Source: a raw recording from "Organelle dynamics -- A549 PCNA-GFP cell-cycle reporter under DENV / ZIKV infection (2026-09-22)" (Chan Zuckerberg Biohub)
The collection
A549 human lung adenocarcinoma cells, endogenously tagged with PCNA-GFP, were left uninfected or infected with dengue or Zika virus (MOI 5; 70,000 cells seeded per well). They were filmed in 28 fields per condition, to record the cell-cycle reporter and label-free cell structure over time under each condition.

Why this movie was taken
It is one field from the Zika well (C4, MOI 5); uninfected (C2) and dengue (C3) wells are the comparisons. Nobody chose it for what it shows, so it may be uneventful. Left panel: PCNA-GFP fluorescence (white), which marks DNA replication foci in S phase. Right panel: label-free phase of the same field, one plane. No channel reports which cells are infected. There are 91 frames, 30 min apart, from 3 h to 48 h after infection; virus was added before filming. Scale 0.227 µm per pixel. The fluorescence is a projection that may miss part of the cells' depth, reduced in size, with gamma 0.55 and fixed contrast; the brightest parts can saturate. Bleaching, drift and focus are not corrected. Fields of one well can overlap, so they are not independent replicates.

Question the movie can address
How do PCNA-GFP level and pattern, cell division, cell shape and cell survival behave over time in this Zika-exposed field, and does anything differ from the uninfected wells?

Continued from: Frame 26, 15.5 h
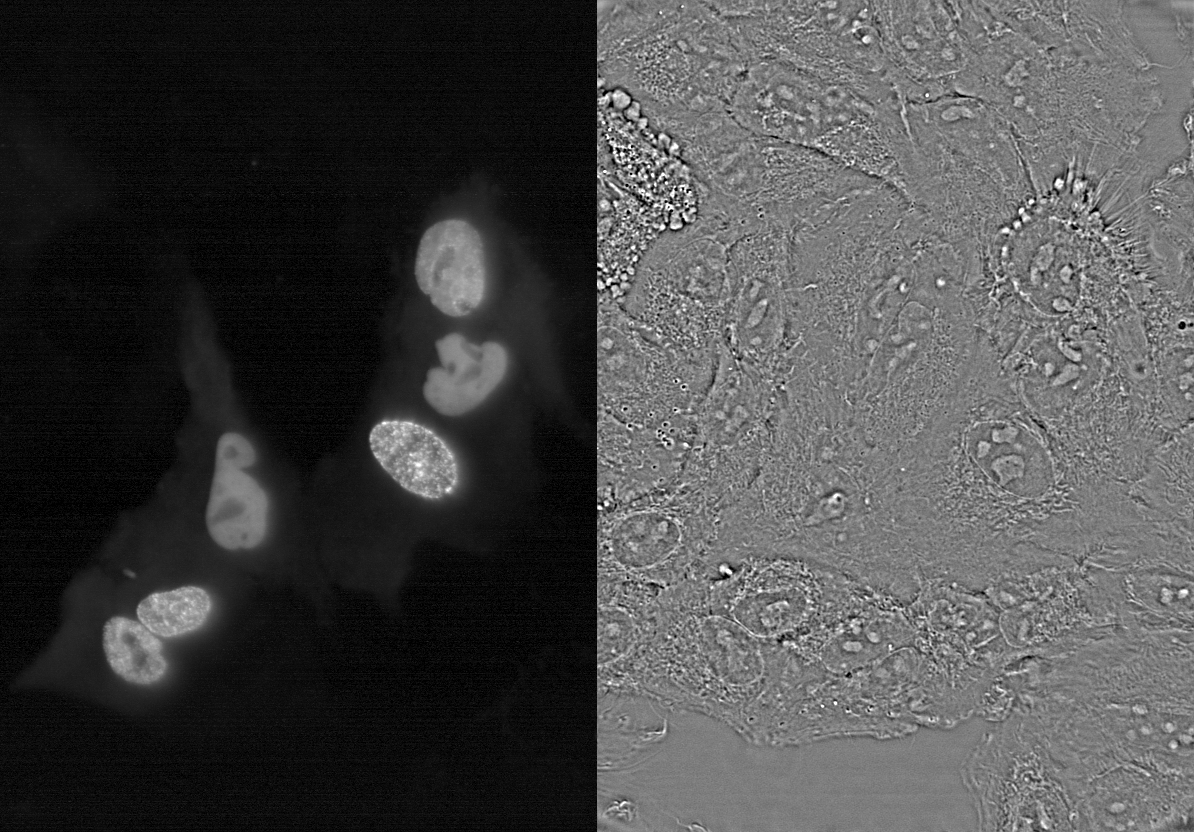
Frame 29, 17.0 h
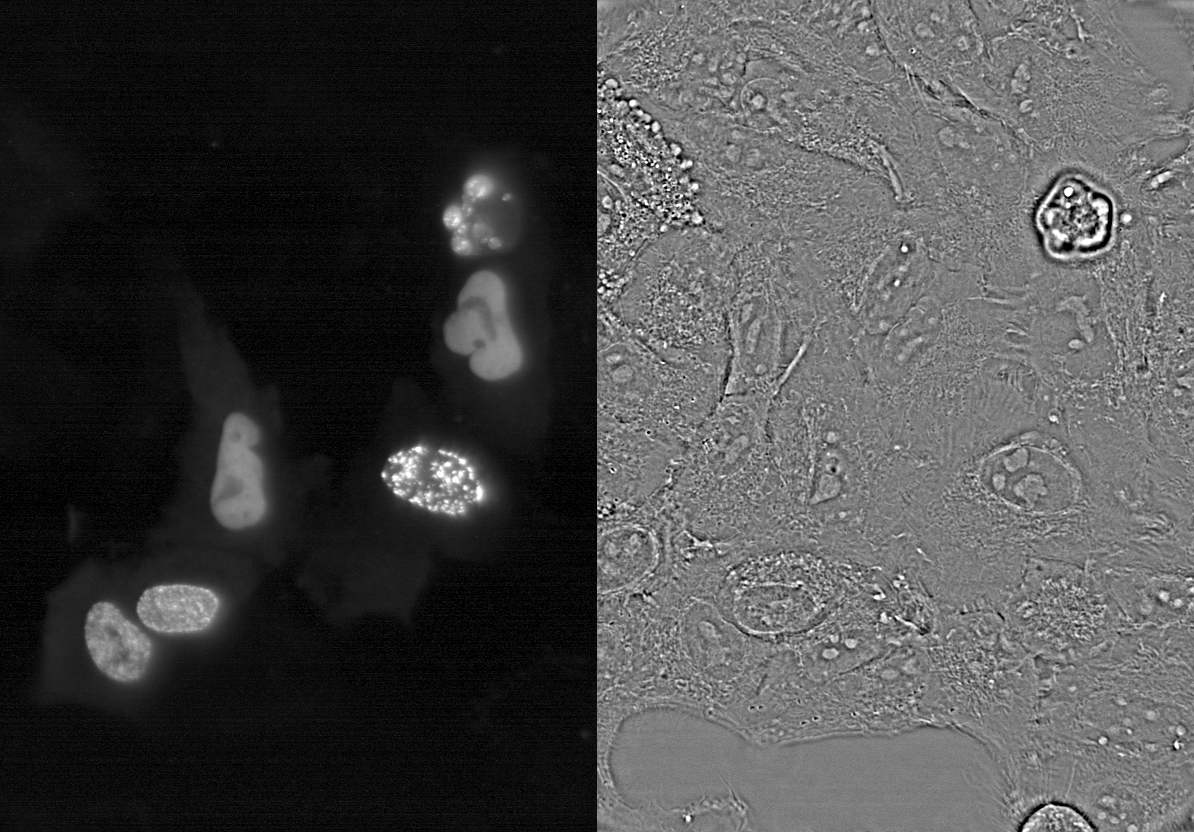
The upper labelled cell is dying, almost certainly by apoptosis. Between 15.5 and 16.0 h its intact nucleus breaks into separate PCNA-filled globules while the cell rounds and blebs violently. By 17.0 h the fragments are compact and bright, and the blebs have collapsed into a small, refractile body. In apoptosis elsewhere, caspases cut the lamina and activate ROCK1, driving this fragmentation and blebbing. A diffuse GFP haze remains around the fragments, suggesting the membrane has not yet fully ruptured. The retraction at 15.5 h now looks like the onset of death rather than migration. The cell had not entered mitosis and may still have been in S phase; Zika, replication stress or background death could be responsible.

The middle nucleus gathers PCNA into larger, brighter foci while its nucleoplasm empties, probably late S, though stressed forks are possible. The paired nuclei still replicate, the daughters remain smooth as in G1, and an unlabelled cell at the field edge rounds, possibly for mitosis.

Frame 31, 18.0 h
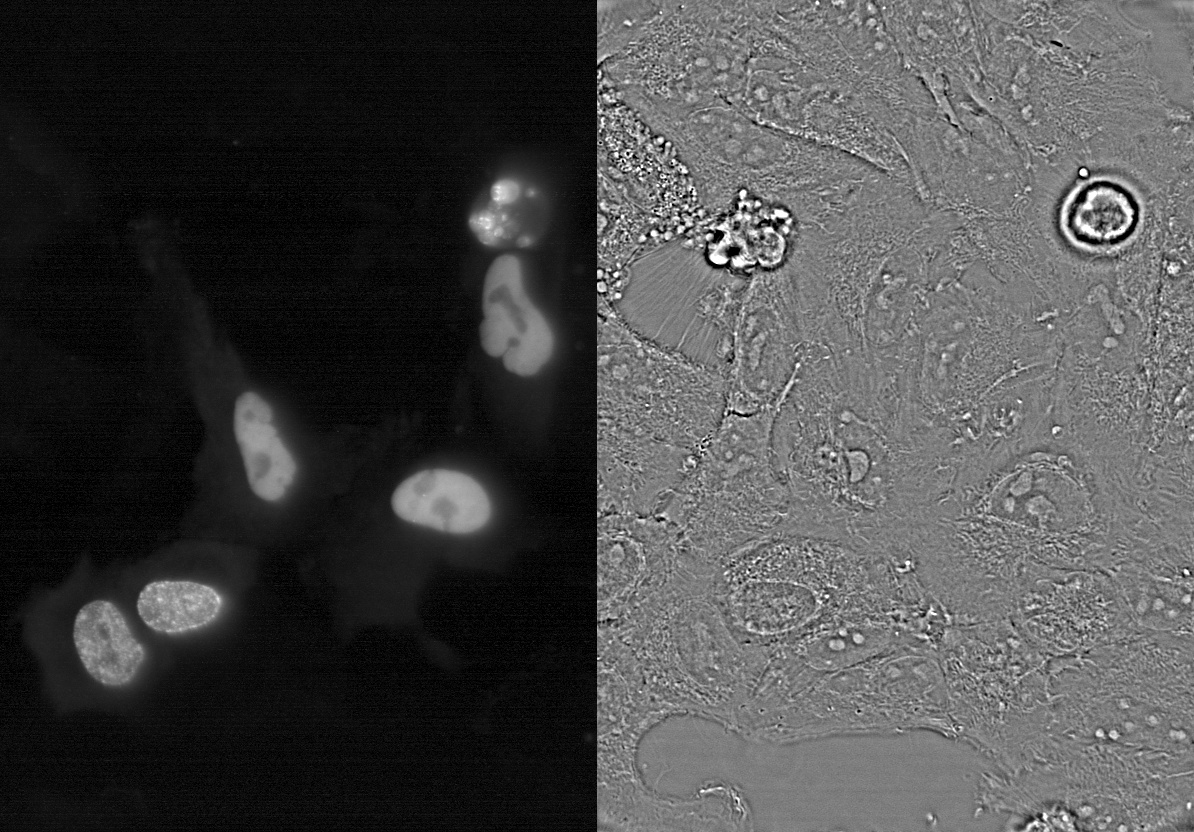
The middle cell finishes bulk DNA synthesis and enters G2. Its large PCNA foci at 17.0 h are nearly gone by 17.5 h, leaving a few specks mainly at the nuclear rim, and by 18.0 h PCNA is smooth around the nucleoli with perhaps one speck left. The signal evens out within the nucleus rather than disappearing, as expected when clamps are unloaded into the soluble pool. S phase took about 11 h, and this rapid clearing makes the stressed forks suggested at 17.0 h unlikely.

An unlabelled spread cell beside the granule-packed one collapses between 17.5 and 18.0 h into a blebbing, refractile cluster, baring substrate crossed by retraction fibres. Apoptosis seems likeliest, but a blebbing division is possible; respreading would distinguish them.

The apoptotic body becomes rounder yet keeps its GFP haze and PCNA-filled fragments, so its membrane probably still holds. The paired nuclei still replicate, and the recent daughters remain in apparent G1.

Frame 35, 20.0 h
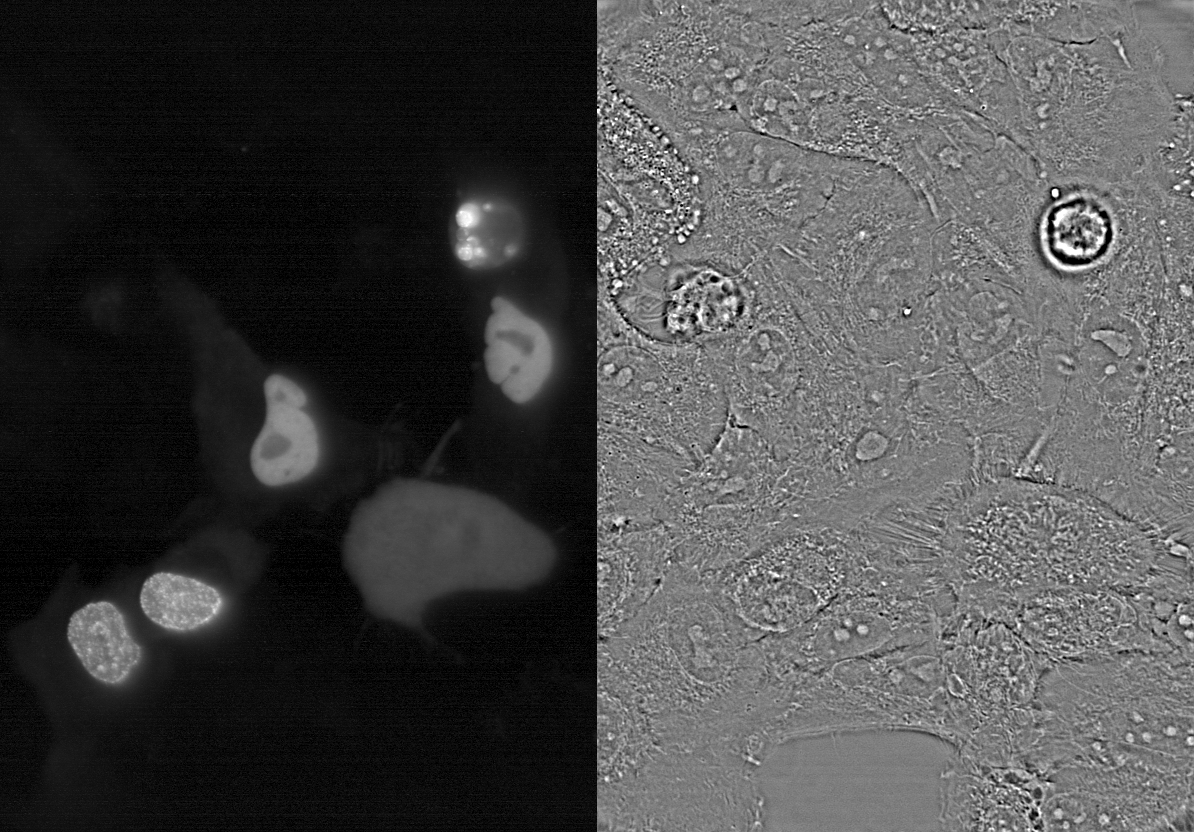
The middle labelled cell passes from G2 into mitosis, so the DNA it finished copying near 18.0 h met the conditions for mitotic entry. Its PCNA stays nuclear and smooth through 19.5 h, while the nucleolar gaps become less distinct, perhaps as nucleoli begin to dissolve. By 20.0 h PCNA fills a contracted cell with retraction fibres: the envelope has broken down and diluted PCNA through the cytoplasm. G2 lasted roughly 2 h, as in the earlier replicator, so I see no sign of a G2 delay. Division is still to come.

The collapsed cell beside the granule-packed one loses its blebs and refractility but becomes a swollen, vacuolated body rather than two spread daughters. That favours death, probably with late membrane failure.

The apoptotic body keeps its haze about four hours after fragmentation, so it still holds soluble protein. One paired nucleus has now had foci for over 11 h, and its partner for about 7 h. The recent daughters remain smooth, consistent with G1, while neighbours spread into the lower gap.

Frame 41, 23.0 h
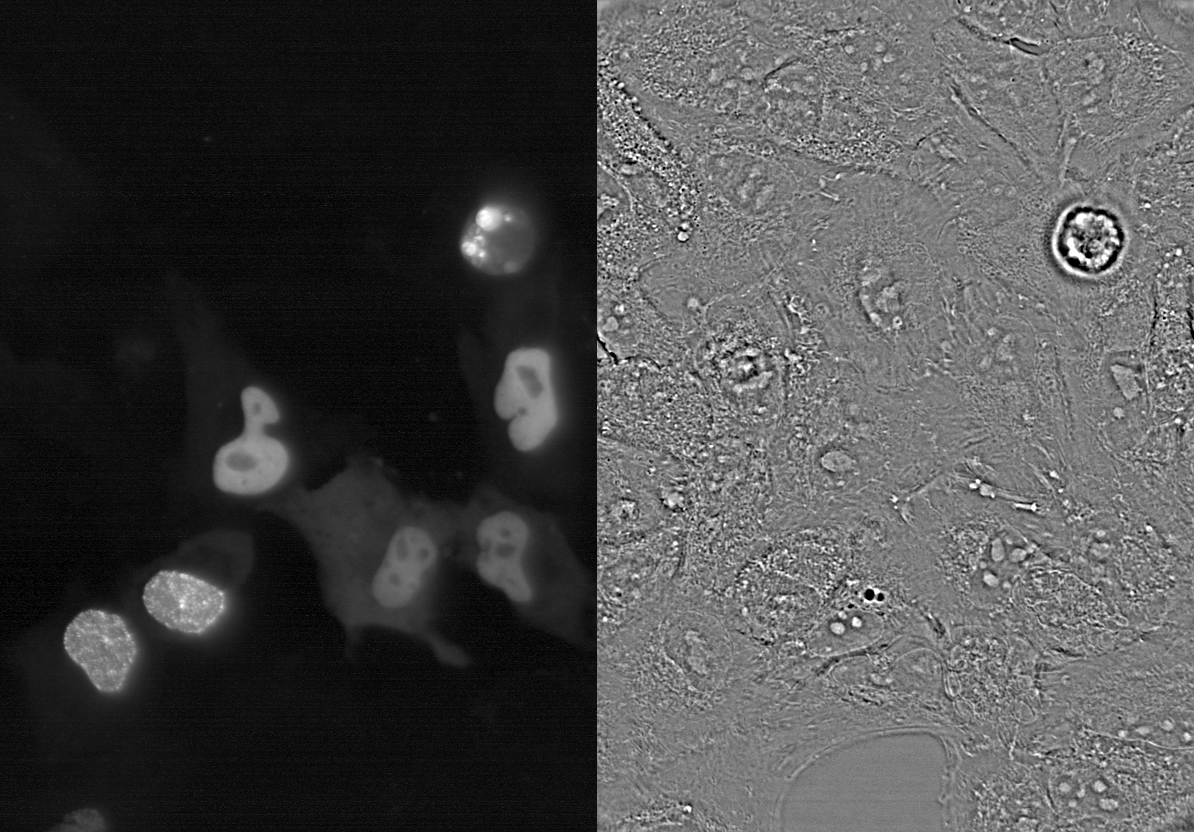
The middle labelled cell completes mitosis, and its daughters rebuild nuclei. By 20.5 h cytokinesis has pinched it into two blebbing lobes with no visible nuclear PCNA; by 21.0 h both daughters are spreading and PCNA is gathering in resealed nuclei, so envelope breakdown to import again took about an hour. Their nuclei then show several PCNA-poor gaps, probably re-forming nucleoli, while cytoplasmic PCNA stays substantial.

Both paired nuclei remain in S phase. The right one develops brighter, clustered foci by 23.0 h, suggesting later replication. The older daughters are still smooth, as in G1, about 11 h after division; the left one's nucleus narrows to a neck between two lobes, probably squeezed by the cytoskeleton.

An unlabelled cell at the left edge rounds by 20.5 h and that area is flat by 21.5 h, fitting division. The swollen body ends as a corpse: a balloon-like membrane stands off it at 20.5 h and collapses by 21.0 h, leaving shrinking granular debris that drifts over a neighbour's intact nucleus while neighbours spread into the bare patch. That fits late membrane failure, not respreading. The apoptotic body still holds soluble GFP.

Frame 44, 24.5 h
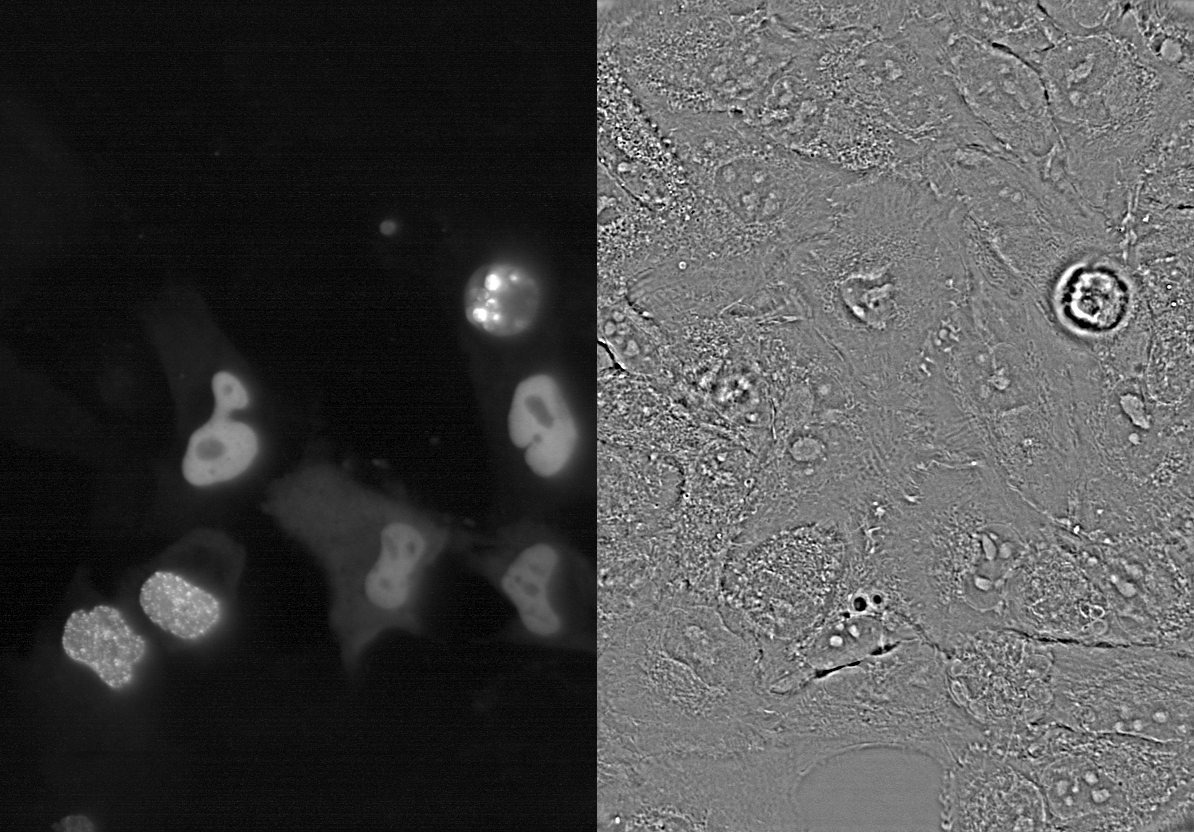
The paired nuclei advance to coarser replication patterns. The left one, evenly and finely speckled at 23.0 h, now has larger, well-separated foci, some along its rim; the right one keeps clustered foci. This suggests clamps shifting to later-replicating chromatin, so forks are still moving. The first of the pair to start has now replicated for about 16 h, against about 11 h for the middle cell. Its S phase is therefore slow, but replication stress, a Zika effect and ordinary variation all remain possible.

The younger daughters stay in apparent G1. Each still has several nucleolar gaps and substantial cytoplasmic PCNA, and one retracts a long tail while its opposite margin spreads, probably migrating away from its sister. The older daughters remain smooth about 13 h after division, with no S-phase entry.

The apoptotic body shifts toward a neighbour but stays round and keeps its GFP haze 8.5 h after fragmentation, so it is neither visibly engulfed nor fully ruptured.

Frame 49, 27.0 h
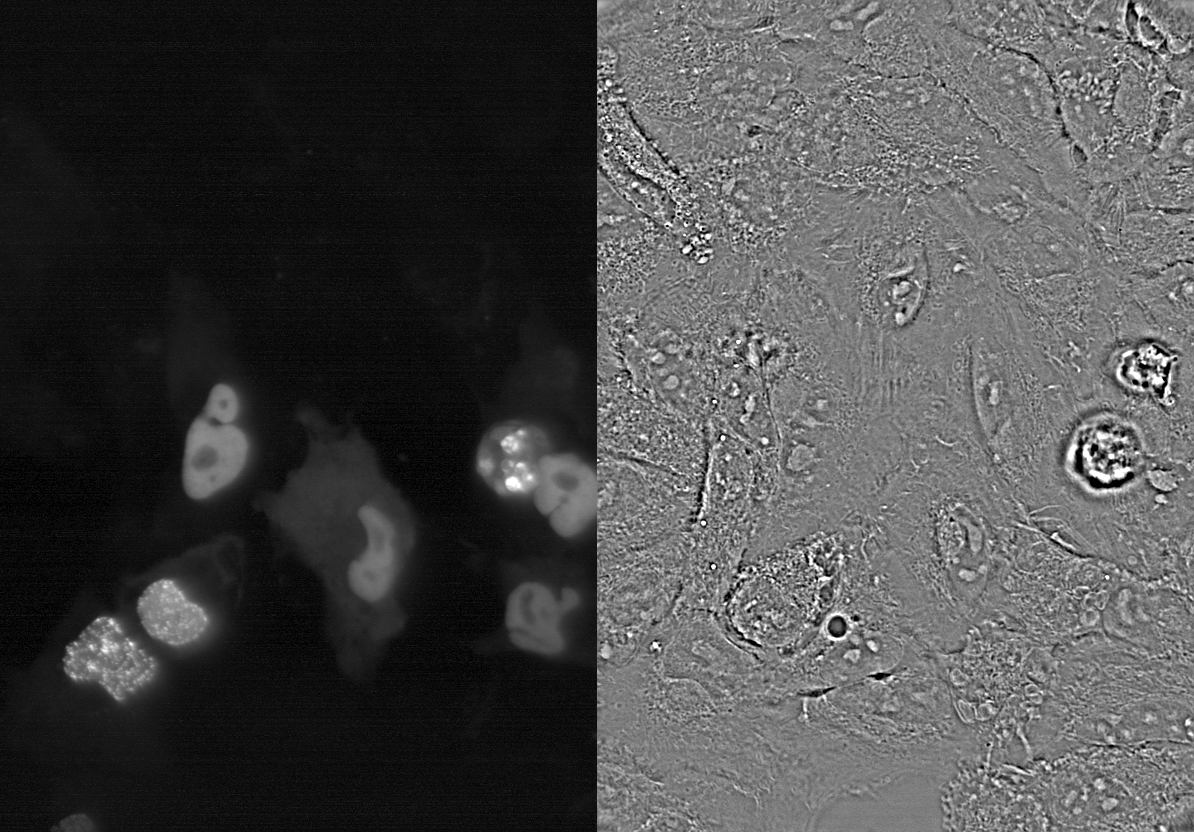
A second clear cell death occurs, in an unlabelled cell beside the apoptotic body. It turns granular by 25.5 h, collapses into a blebbing, refractile cluster by 26.0 h and compacts by 27.0 h without forming two daughters, which fits apoptosis. A cell at the upper corner shows large clear compartments from about 25.5 h; Zika causes vacuolation in other cells [PMC6971992], but infection is unmarked.

The right paired cell is reorganising while it still replicates. A rounded, granular, PCNA-poor zone fills its cytoplasm on one side and presses the nucleus flat, and by 26.5 h its border is sharp. Zika replication vesicles cluster on one side of the nucleus in infected A549 cells [PMC13288479], so a viral factory is possible; other organelle clustering would look similar.

The earlier apoptotic body, still holding soluble GFP after about 11 h, is carried against an older daughter's nucleus; engulfment is not shown.

The younger daughters separate further: their thin connecting process is lost by 27.0 h, while the left one extends a ruffling margin and its nucleus bends into a crescent. Both daughter pairs remain without foci, the older about 15.5 h after division. The paired nuclei keep coarse foci, so neither has finished S phase.

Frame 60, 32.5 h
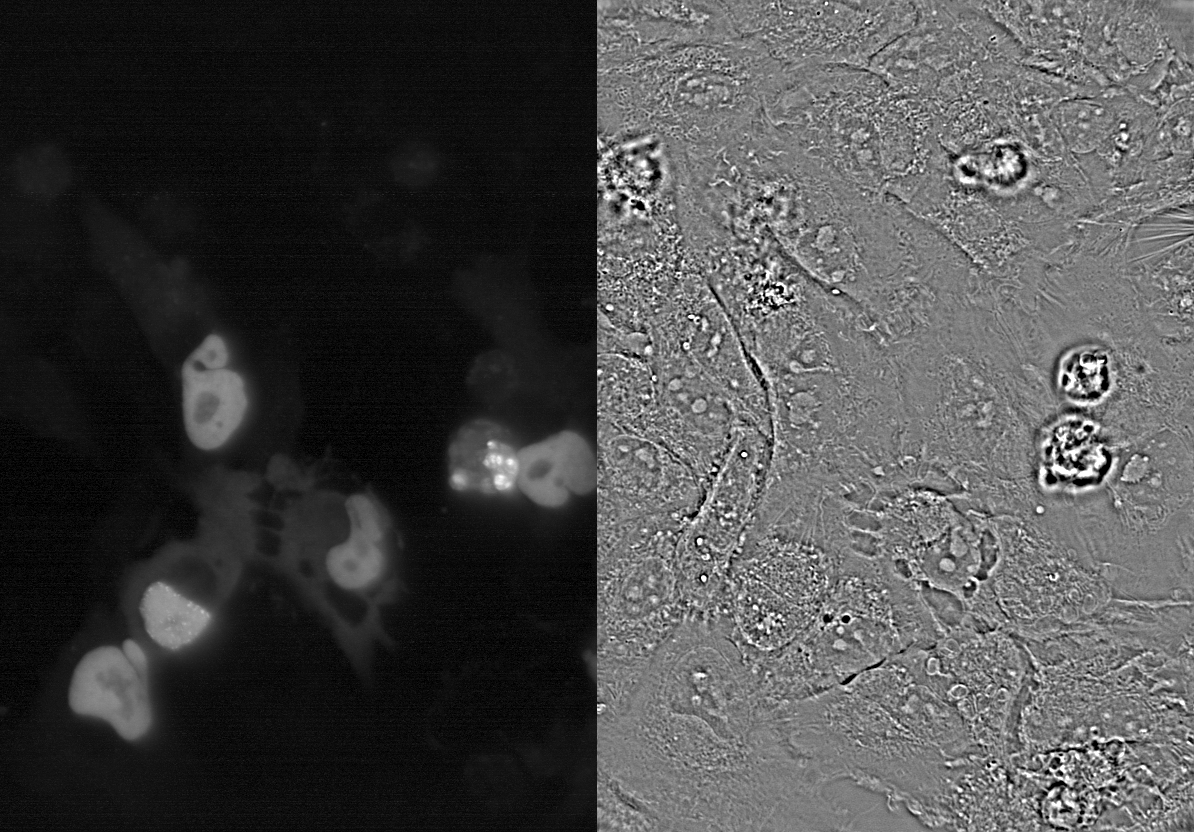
Death is spreading among the unlabelled and weakly labelled cells. One near the top becomes densely granular by 29.0 h and persists as refractile bodies from 30.0 h; a spread cell beside the granule-packed one collapses onto retraction fibres at 29.5 h and is granular remains by 31.0 h; the granule-packed cell itself rounds and blebs at 31.0 h and is compact by 31.5 h; and a cell in the lower corner breaks into a blebbing cluster by 31.5–32.5 h. Three uninfected fields show no such build-up of corpses by this time, so a Zika cytopathic effect is likely, though infection is unmarked.

The left younger daughter's crescent nucleus curves around a rounded, PCNA-poor zone, as the right paired nucleus already does, and from about 30.5 h holes open in its cytoplasm. Viral factories and vacuoles are plausible; thinning lamellae could also make holes.

The left paired nucleus finishes S phase: large foci at 29.0 h shrink to one speck by 30.0 h, then smooth PCNA, probably G2. Its S phase lasted about 17.5 h, long for this field but close to the 15–16 h of some uninfected nuclei. Its partner still replicates. The left older daughter remains focus-free 21 h after division, suggesting prolonged G1 or quiescence.

